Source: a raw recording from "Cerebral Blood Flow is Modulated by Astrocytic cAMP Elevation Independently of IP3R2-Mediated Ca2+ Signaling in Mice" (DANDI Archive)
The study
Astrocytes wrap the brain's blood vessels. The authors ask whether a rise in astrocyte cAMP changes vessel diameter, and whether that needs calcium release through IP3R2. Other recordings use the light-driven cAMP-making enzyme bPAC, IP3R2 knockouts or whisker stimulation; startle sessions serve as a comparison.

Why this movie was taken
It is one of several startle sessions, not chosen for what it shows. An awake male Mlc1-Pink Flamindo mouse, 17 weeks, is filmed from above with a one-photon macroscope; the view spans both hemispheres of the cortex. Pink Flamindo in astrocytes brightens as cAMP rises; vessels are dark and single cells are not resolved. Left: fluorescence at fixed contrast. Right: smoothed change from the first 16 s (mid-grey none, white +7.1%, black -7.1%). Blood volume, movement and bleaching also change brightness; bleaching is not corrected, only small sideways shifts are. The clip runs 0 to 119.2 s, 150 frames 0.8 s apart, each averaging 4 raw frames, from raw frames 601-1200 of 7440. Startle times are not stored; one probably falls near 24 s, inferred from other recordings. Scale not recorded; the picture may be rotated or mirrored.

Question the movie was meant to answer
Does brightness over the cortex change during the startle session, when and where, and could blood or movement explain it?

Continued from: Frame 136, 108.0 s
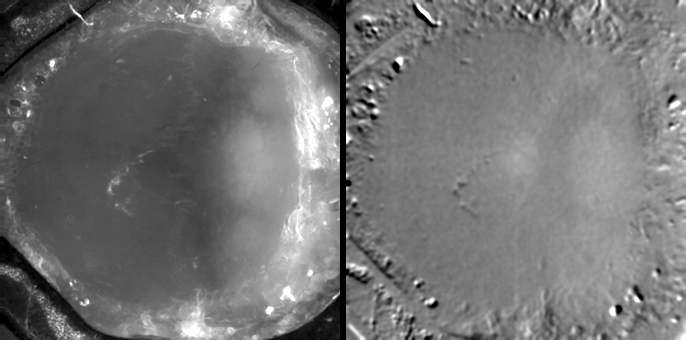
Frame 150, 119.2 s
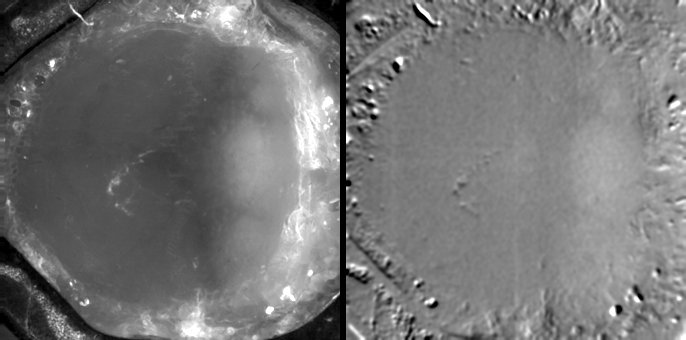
The plateau partly recovers as the central site fades. The tissue between the former arms climbs from 1.6% at 108-110 s to about 2% by 115-118 s and ends at 1.9%, just short of the 2.2% it held before the third response. A similar dip and recovery followed the first response, which would fit vessels dilating after a bout of arousal and blood volume then returning over several seconds. The level it returns to could still include raised astrocyte cAMP, or a lasting change in blood or depth.

The central site peaks at a little over 2% around 110 s, with only a hint of one arm, then declines to about 0.7% and is barely visible by 117.6-119.2 s. This gradual loss, unlike the earlier collapses, is slow enough for cAMP clearance, but the reused site still favours slow venous refilling. The rim's edges hardly change.

Brightness therefore changed repeatedly, but blood or depth movement could explain most of it. With the remaining cortex ending at or just below reference, no cortex-wide cAMP rise is demonstrated, though bleaching could hide a small one.

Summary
Astrocyte endfeet sheathe cortical vessels. In other work, noradrenaline can raise astrocyte cAMP, but slowly and mainly when release is prolonged; a startling air puff gave no detectable rise (PMC6981284). Arousal also changes blood volume, so Pink Flamindo brightness can mix both.

The system stayed within about 0.6% of reference until 24.0 s, with one faint central flicker at 12.0 s. A central patch and two side areas then brightened within 0.8 s, joined into a three-armed pattern, held near 6% with one brief collapse at 29.6 s, and fell at 32.0 s, leaving a 3% central remnant. The same pattern returned at 52.8-58.4 s and, after a forerunner at 97.6-99.2 s, at about 101-105.6 s, each peaking near 6%. Connected venous sinuses losing and regaining blood probably explain these shared, switch-like changes. No vessel outline was traced, but the patch lies on the darkest part of the resting field.

Tissue between the arms also rose with each response. The whole field dipped by 35-36 s, then the tissue between the arms brightened slowly to 2.4% by 48 s and held 1.8-2.3% between later responses. It peaked at 3.9% with the third, dipped to 1.6% by 108 s and ended at 1.9%. This slower part could include raised astrocyte cAMP, lower blood volume or a lasting depth change.

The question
Partly answered. Brightness clearly changes, first at about the inferred startle time. The changes are strongest on the branches (24.0-32.8, 52.8-58.4 and 97.6-105.6 s), weaker across the whole field at the same moments, and slow between the arms. Blood could explain all of them. Falls from 4-6% to below 1% within two or three frames are implausible for cAMP clearance; in the bPAC recording, brightness took well over ten seconds to decline. Sideways movement explains none of it well: the field turned by about 0.2 degrees at 26.4 s, after the first response began, and hardly moved again. Depth movement remains possible. The plateau is compatible with sustained cAMP but does not demonstrate it. Cortex beyond the arms held only about 0.4% at 43-52 s and ended near reference, so no lasting cortex-wide cAMP rise is shown, though bleaching or background light could hide a small one. Without startle times, causation is unproven.

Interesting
1. The same branches respond three times without weakening, and a similar Y appears near 23-26 s in four other startle sessions. They may be the venous sinus confluence and its tributaries, losing blood as the mouse tenses; early haemoglobin loss from large draining and meningeal veins is known at running onset (PMC11931294). I am fairly confident in shared venous anatomy, less in the cause of emptying. Label plasma, image haemoglobin absorption and record muscle activity, with a cAMP-insensitive fluorophore to expose blood and depth effects.

2. The plateau stays between the arms, largely in the lobed area brightest at rest. Bergmann glia or astrocytes of cerebellum or midbrain may respond differently from cortex, or sensor supply may simply set what is detectable. Confidence is low. Map expression and anatomy by histology, then repeat with a cAMP-insensitive sensor mutant and beta-adrenergic blockade.

3. The field dims a few seconds after the first and third responses (35-36 and 107-108 s), then recovers; three of the four other startle sessions show a similar dip. Delayed arousal-driven dilation could raise blood volume. Confidence is moderate, since the second response had only a slight dip. Record two-wavelength reflectance, pupil and locomotion with timed startles.

